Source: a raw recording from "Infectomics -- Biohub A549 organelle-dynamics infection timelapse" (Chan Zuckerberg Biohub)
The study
Live A549 human lung adenocarcinoma cells carrying fluorescent reporters are filmed on Mantis, a combined label-free and light-sheet microscope, with or without virus, to follow organelles during infection. With this marker there are 16 fields of Zika virus at MOI 5 (well B3) and 4 uninfected fields (well A3). Fields of one well may overlap.

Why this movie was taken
It is one Zika field of that collection, not chosen for its content. Left: fluorescence, green = TOMM20 (mitochondria; inferred, as the archive labels the plate's wells G3BP1), magenta = pAL17, a viral infection reporter. From general knowledge, not the record, such flavivirus sensors are anchored in the endoplasmic reticulum and move to the nucleus if the viral protease cuts them. Right: label-free phase, one plane. 67 frames, 30 min apart, 3 to 36 h after infection; 0.227 µm per pixel. About half the frames are empty and black, many of them late; frame 25 lacks both fluorescence channels. Fluorescence is a projection that may miss part of the cell depth, with gamma 0.7 and possible saturation; bleaching, drift and focus are uncorrected.

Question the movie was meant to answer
Do reporter location, mitochondria and cell shape change after Zika virus is added, and if so when and in which cells?

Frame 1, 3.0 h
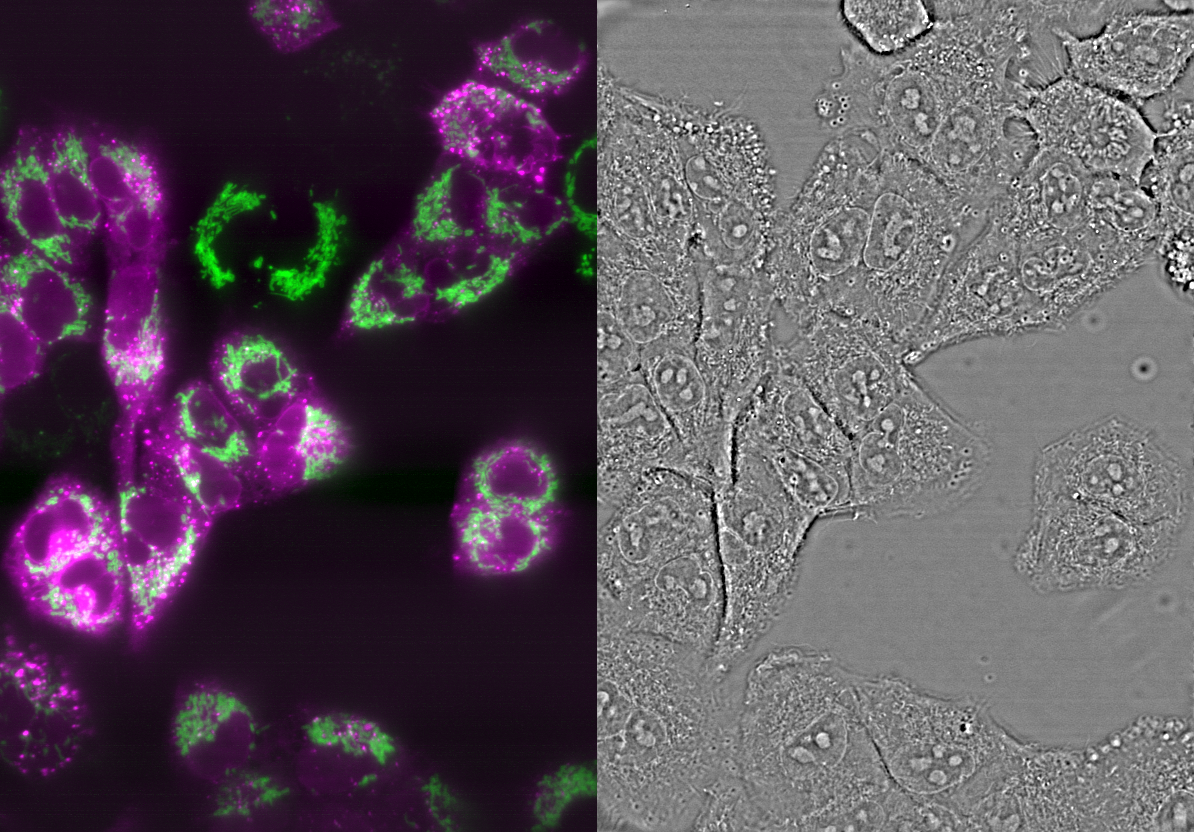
These A549 cells, an epithelial-like lung cancer line, grow as flat, touching islands, and each carries two readouts of infection. TOMM20, in the outer mitochondrial membrane, outlines the mitochondrial network. The pAL17 reporter should report viral protease activity: in sensors of this type, Zika NS2B-NS3, made after the incoming RNA genome is translated at the endoplasmic reticulum, cuts the membrane anchor and frees the fluorescent part to enter the nucleus. The movie asks whether, when and in which cells that happens, and whether mitochondria and cell shape follow.

At 3 h most cells look healthy: they are spread, with smooth nuclear outlines and prominent nucleoli in phase, and their mitochondria form dense, mostly threadlike networks beside or around the nucleus. Reporter level varies widely; a pair of neighbouring nuclei flanked by strongly labelled mitochondria has almost none, so that cell or pair cannot report infection. In many expressing cells the reporter is cytoplasmic, with bright puncta, and the nucleus is darker. A few, including the elongated cell and one at the edge of the central cluster, already show smooth signal over the nucleus. This is early for much protease, so it is probably baseline leakage or overlying cytoplasm in the projection; only a later rise within the same cell would suggest cleavage.

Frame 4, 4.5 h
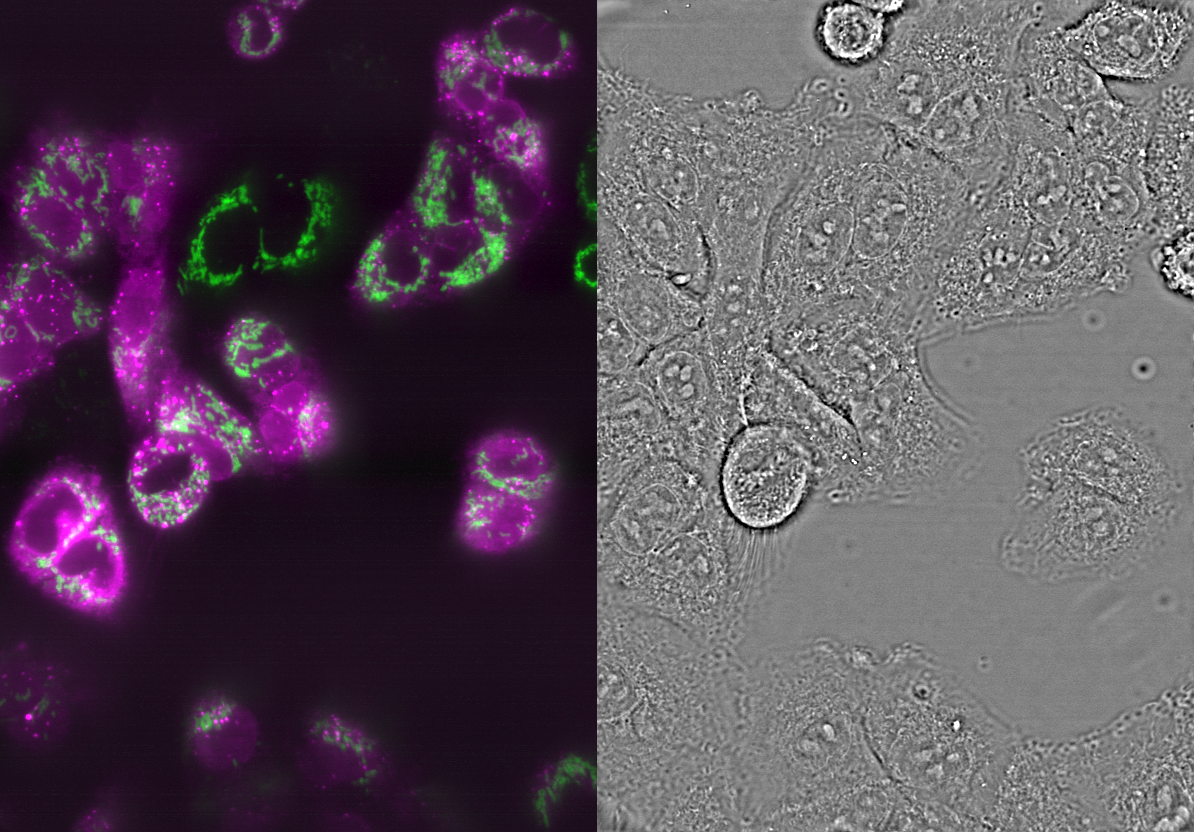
The cells are still cycling, and the clearest shape changes in this interval are mitotic. In the upper-right island, a rounded cell becomes two smaller daughters by 4.0 h, which are flattening by 4.5 h. The tapered cell at the lower end of the central cluster stays spread through 4.0 h, then rounds within one interval, leaving fine retraction fibres on the substrate. Its mitochondria and reporter puncta now surround a dark centre, and phase hints at a chromosome plate. In other cells, mitotic mitochondria are shortened by Drp1-driven fission and membranes are kept out of the spindle; that probably explains this pattern better than viral damage.

The cell at the upper margin has probably divided too: round at 3.5 h, it blebs at 4.0 h, and at 4.5 h it is a smaller, smooth sphere with a second body beside it, partly outside the field. Blebbing is common at cytokinesis, although death cannot be ruled out yet.

No cell shows a sustained shift of reporter into the nucleus. The sparser mitochondria and dimmer reporter at 4.5 h, seen even in flat cells and the reporter-poor pair, probably reflect a changed focal depth. Division will matter later, because nuclear envelope breakdown can redistribute reporter without protease.

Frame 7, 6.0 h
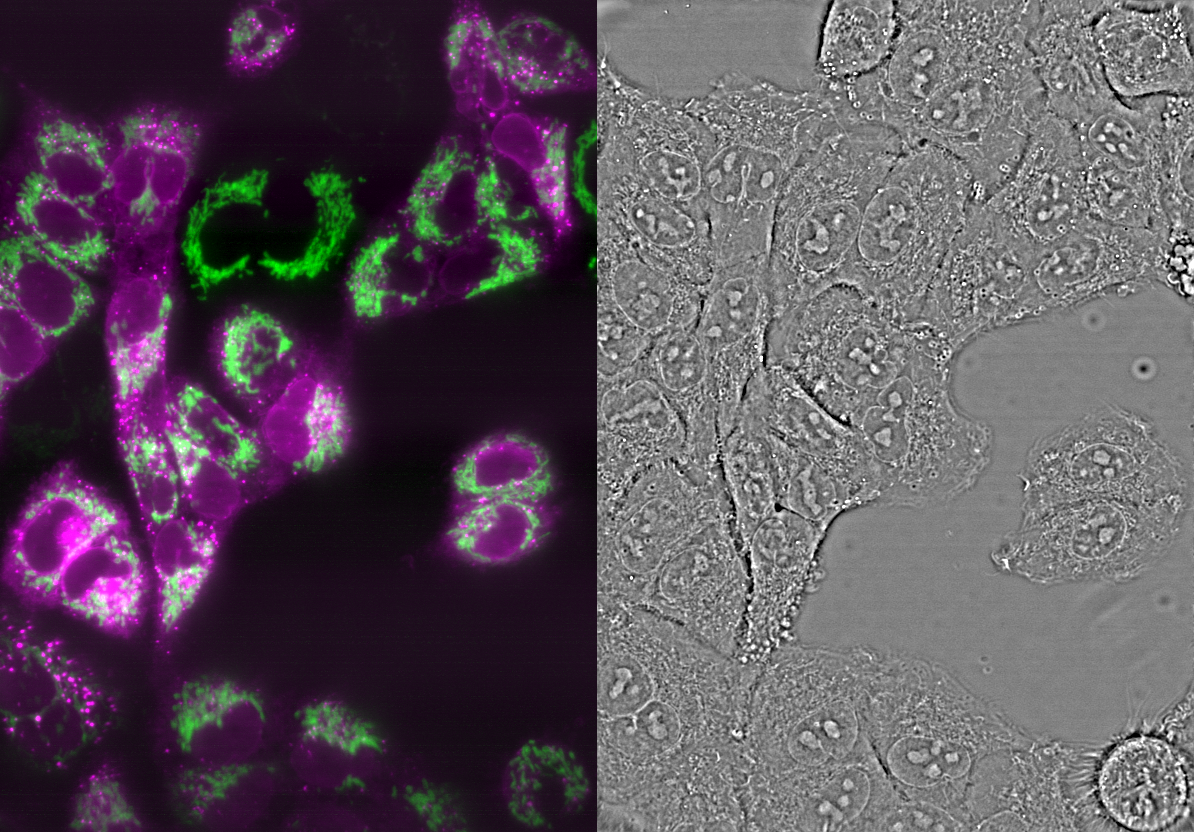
The dividing cell at the lower end of the central cluster completes mitosis, supporting the earlier reading of its rounding. Two compact daughters are present by 5.0 h; they elongate and re-adhere by 6.0 h, with mitochondria spread again around re-formed nuclei. The lower daughter's nucleus, still fairly dark at 5.5 h, carries smooth reporter at 6.0 h, while its sister's stays darker.

The two daughters of the earlier upper-right division differ in the same way. One has a single, smooth nucleus that fills with reporter by 6.0 h; the other holds two or three separate compartments, each outlined by reporter in its envelope, from 5.0 h. Its nuclear envelope probably re-formed around separated chromosome groups or a lobed mass. At this hour viral protease is an unlikely cause, while crowded reporter-bearing membrane is a possible one. Import of soluble reporter as nuclei rebuild could explain the filling, so neither is yet evidence of viral protease.

The blebbing cell at the upper margin broadens and re-adheres, favouring recovery after division over death. A cell at the lower-right edge rounds up after 5.5 h, holding retraction fibres, so mitotic entry continues.

Dense mitochondrial networks return across the field by 5.0 h, supporting focus rather than damage as the cause of their sparseness at 4.5 h. The brightest pair keeps dark nuclei despite abundant cytoplasmic reporter.

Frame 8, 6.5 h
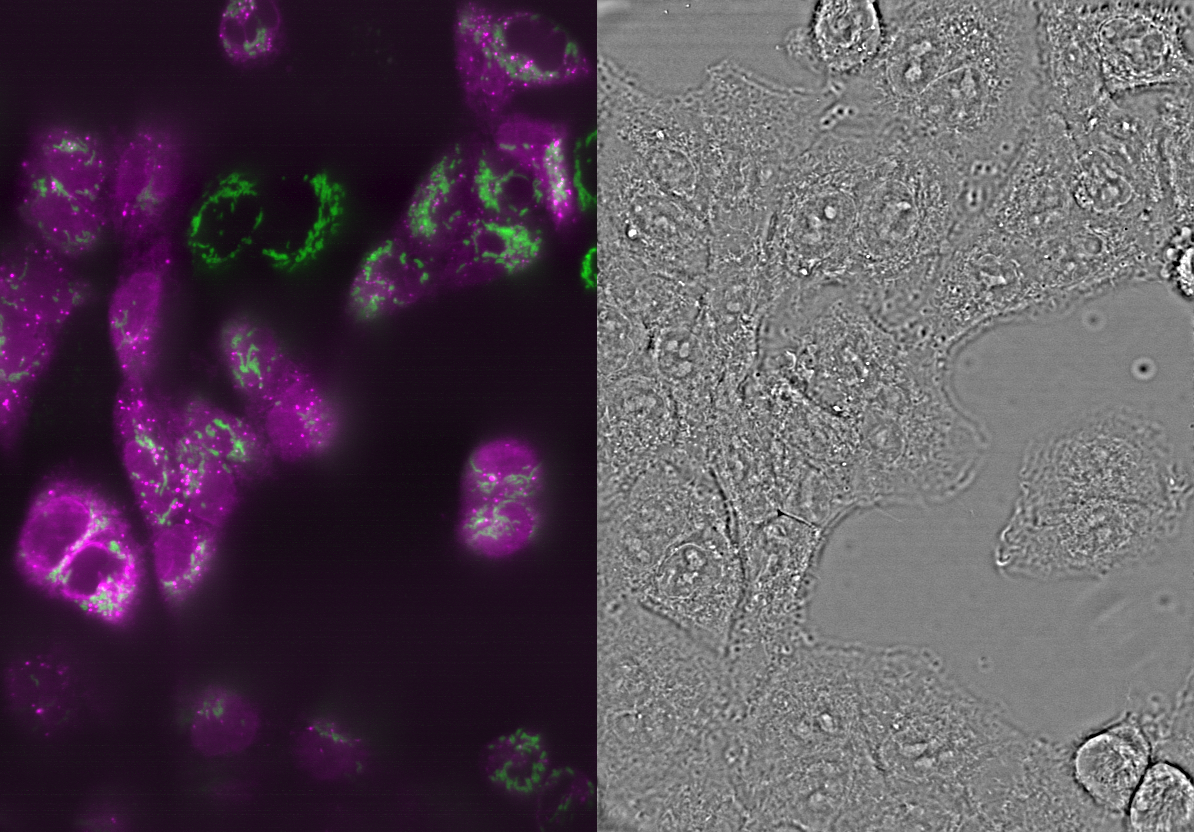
The rounded cell at the lower-right edge completes division within this half hour: two compact cells now sit side by side, each with TOMM20-labelled mitochondria, so both daughters have inherited part of the network. This confirms the earlier reading of its rounding as mitosis, and shows that some cells in the virus-treated well still divide at 6.5 h.

Mitochondria look sparse in nearly every flat cell at once, including the reporter-poor pair, while phase loses nuclear detail. As at 4.5 h, that pattern favours a changed focal depth over mitochondrial loss. Smooth reporter over many nuclei needs the same caution, because puncta now lie across them, probably in overlying cytoplasm. In the brightest pair, one nucleus looks more filled, but its neighbour stays dark inside a labelled rim, as expected for reporter still anchored in the nuclear envelope and ER. Viral cleavage is not established.

The formerly blebbing cell at the upper margin is compact but has an intact nucleus, dark inside a ring of reporter and mitochondria, so it has survived its division and is only slowly re-spreading.

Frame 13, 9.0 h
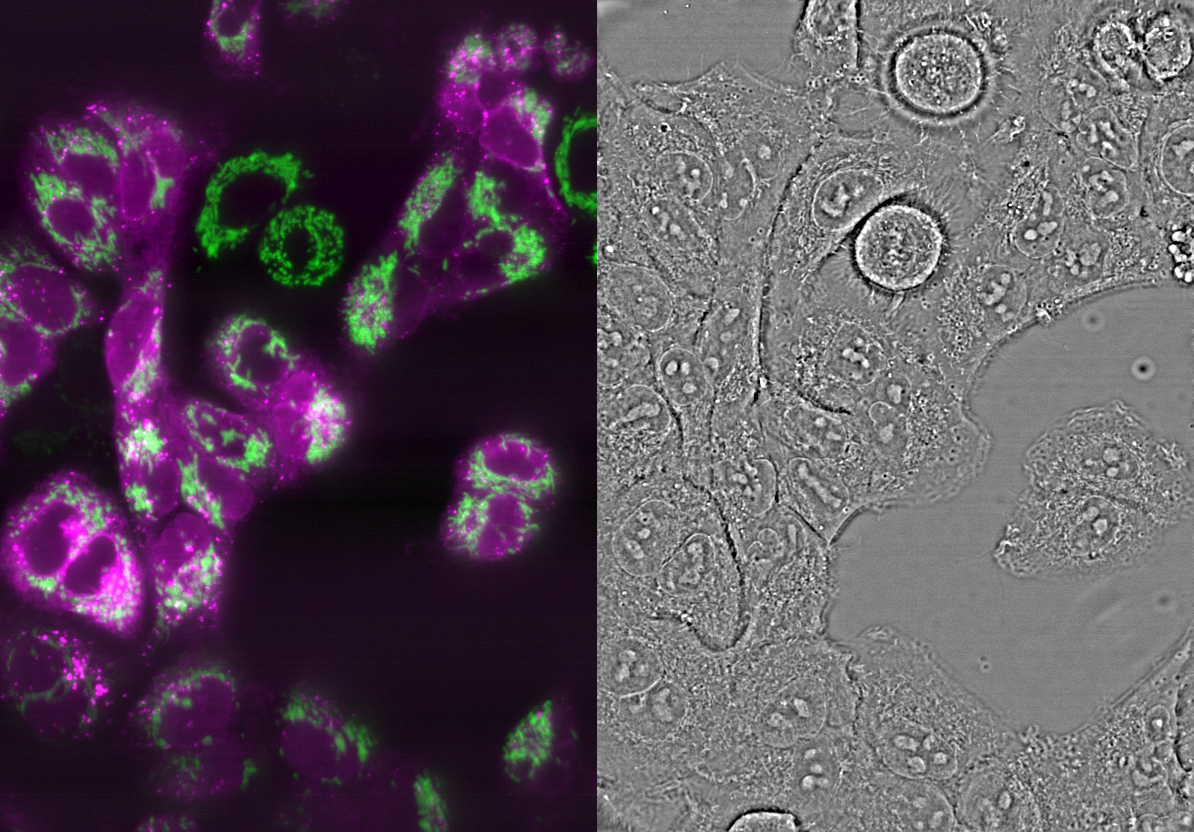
Mitosis still dominates the shape changes. The right-hand cell of the reporter-poor pair, spread at 8.0 h, is a sphere ringed by retraction fibres at 9.0 h, with short TOMM20-labelled mitochondria around a dark centre; fission and exclusion from the spindle region probably explain this. A neighbour near the upper margin, with no evident label, has also rounded. In the upper-right island, a cell still spread at 8.0 h has been replaced by two compact, reporter-positive bodies, most likely new daughters. The lower-right daughters had flattened by 8.0 h, and the formerly blebbing cell is spread at both 8.0 and 9.0 h, again favouring recovery.

The brightest pair argues against viral cleavage: the nucleus that seemed to fill at 6.5 h is now dark, while reporter concentrates in perinuclear patches and puncta. The earlier filling was therefore probably overlying cytoplasm. The elongated cell's smooth nuclear signal persists, consistent with baseline. Dense mitochondrial networks reappear across flat cells as nuclei sharpen in phase, supporting focus rather than mitochondrial growth.

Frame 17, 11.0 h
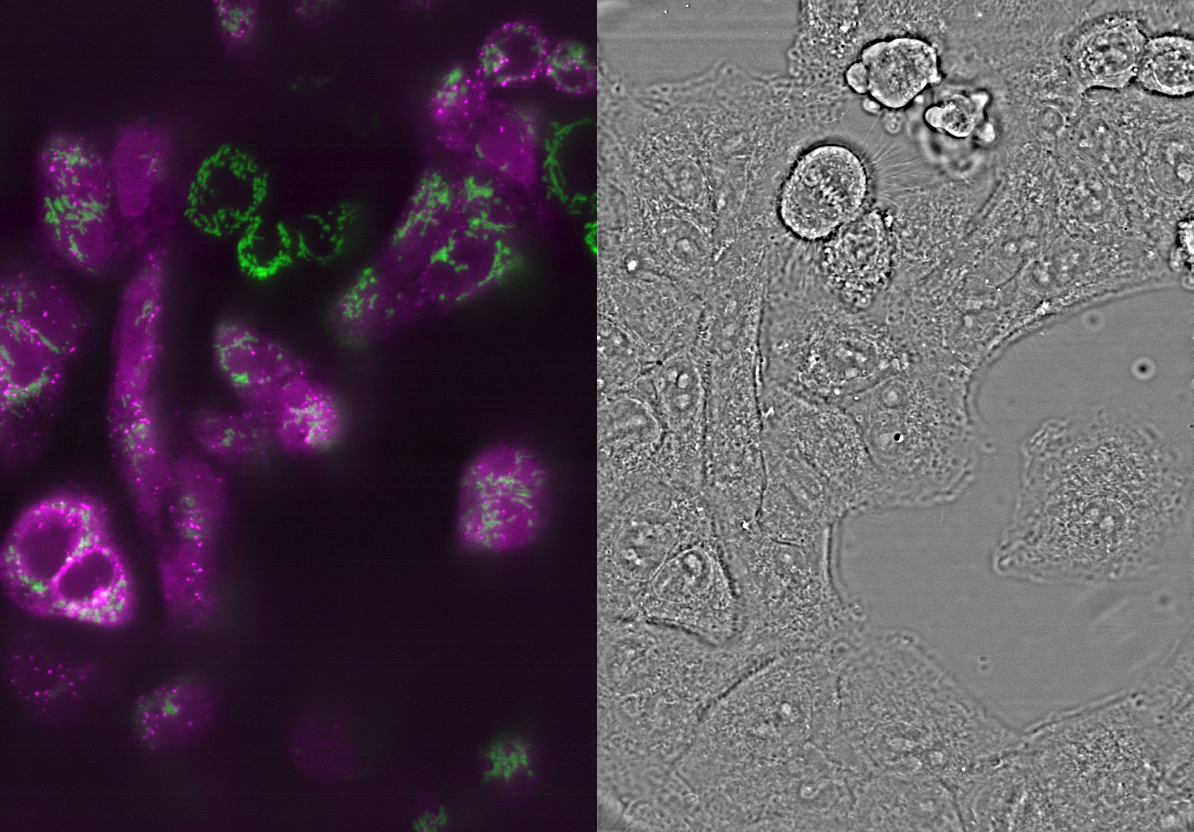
Division now passes to the other half of the reporter-poor pair. The right-hand cell, rounded at 9.0 h, has been replaced by two smaller bodies with TOMM20-labelled mitochondria, one granular and re-adhering, the other flatter, so it has most likely divided. Its left neighbour, spread at 9.0 h, is now a sphere with short mitochondria around a clear centre and a band in phase that looks like a metaphase plate. Both partners therefore still cycle, though their infection status is unreadable.

The unlabelled rounded cell near the upper margin has given way to two blebbing bodies. Blebbing daughters after cytokinesis or dying fragments could both look like this. In the upper-right island, the presumed daughters remain round after two hours, so their re-spreading is slow or stalled.

The brightest pair keeps sharply dark nuclei inside reporter-rich cytoplasm, so protease-driven release remains unseen there. Elsewhere, sparse mitochondria and reporter smeared over nuclei coincide with blurred nuclei in phase, again favouring a changed focal depth over infection.

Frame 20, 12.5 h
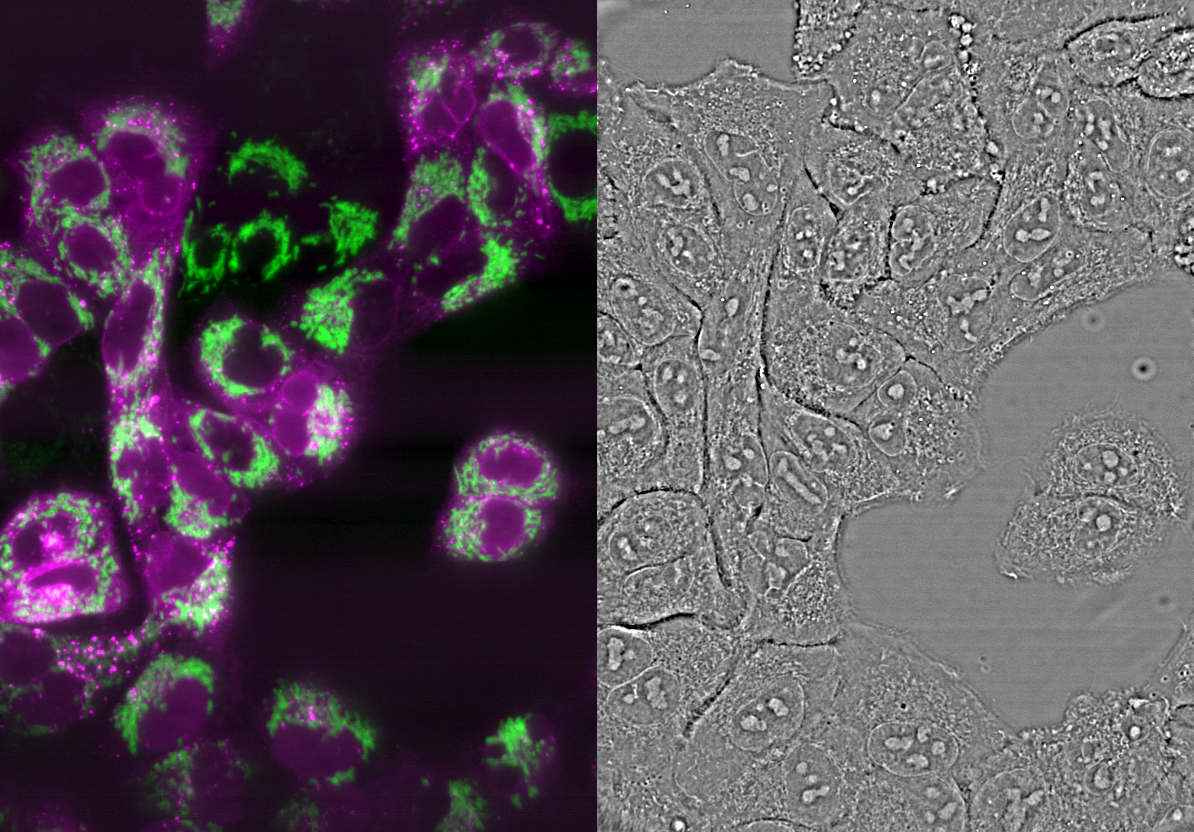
The late mitoses have run their course: no fully rounded cell remains, so division without lasting arrest still dominates the shape changes. Flat cells with small nuclei and TOMM20-labelled mitochondria now occupy the reporter-poor pair's site, most likely its daughters. Spread, unlabelled cells have also replaced the two blebbing bodies at the upper margin, favouring post-mitotic blebbing over death. The upper-right daughters are flattening too, so their re-spreading was slow rather than stalled.

The brightest pair changes most: reporter is massed beside the lower nucleus, now a narrow slit, with another patch over the upper one. Zika's perinuclear ER remodelling can indent nuclei in this way, but crowded membranes from reporter overexpression, or a different focal depth, could too. The nuclei stay darker, so cleavage is unproven.

Sharper focus shows the elongated cell's nucleus only dimly filled, so overlying cytoplasm probably exaggerated its earlier signal. A cell in the central cluster with a two-lobed or double nucleus carries smooth nuclear reporter, making it a candidate to follow.

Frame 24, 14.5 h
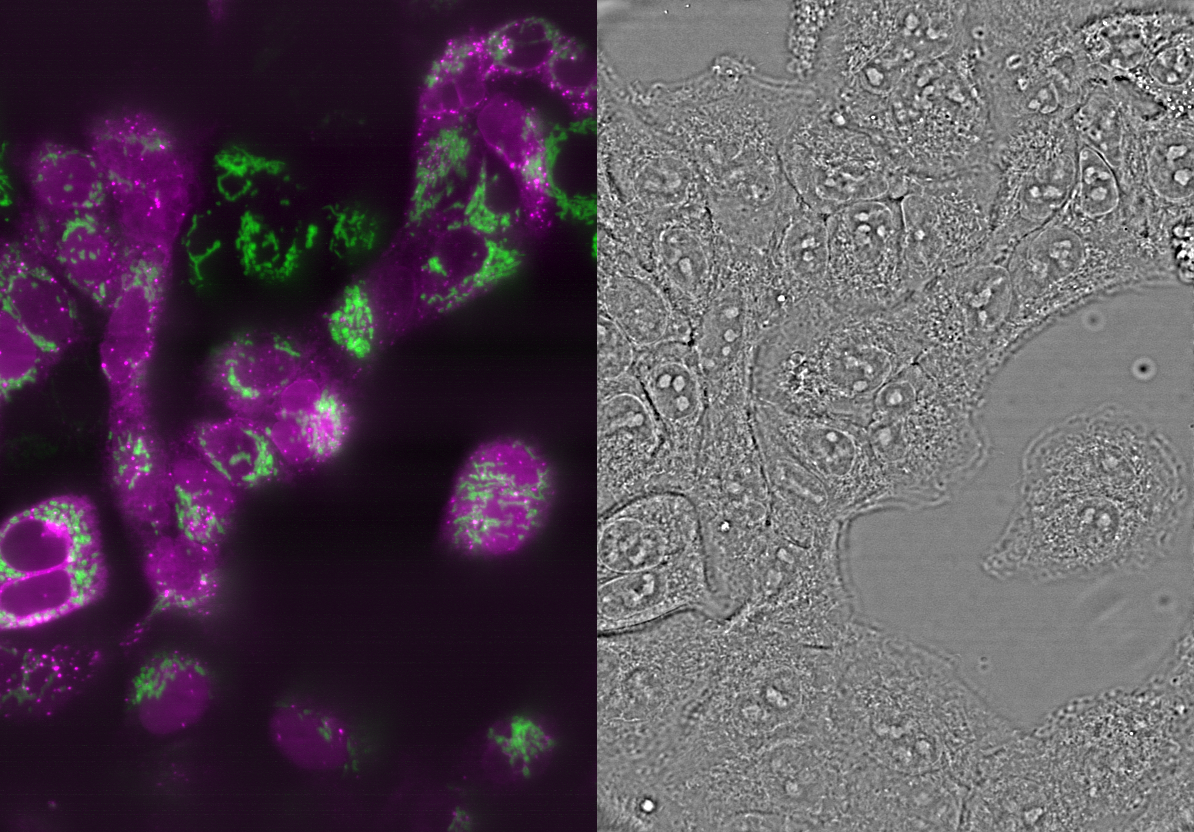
The brightest pair again argues against viral protease release. Its lower nucleus, a narrow slit at 12.5 h, is now a full oval, and both nuclei stay dark inside a sharp, continuous reporter rim, with the reporter still looking anchored in nuclear envelope and ER. The large reporter mass beside the slit has gone, leaving a patch near the upper nucleus, so the earlier indentation was either reversible or a different focal level; this weakens the idea of lasting, Zika-induced ER remodelling. The pair's mitochondria are short dots and small rings, which could mean fragmentation or swelling from stress, or better resolution here, and similar short pieces were already present.

The two-lobed candidate keeps smooth nuclear reporter without a clear rise, so it looks like baseline. Elsewhere mitochondria thin out and cross nuclei, including in the isolated pair, where phase detail also softens; changed focal depth explains this best. No cell is clearly rounded up for mitosis or visibly dying.

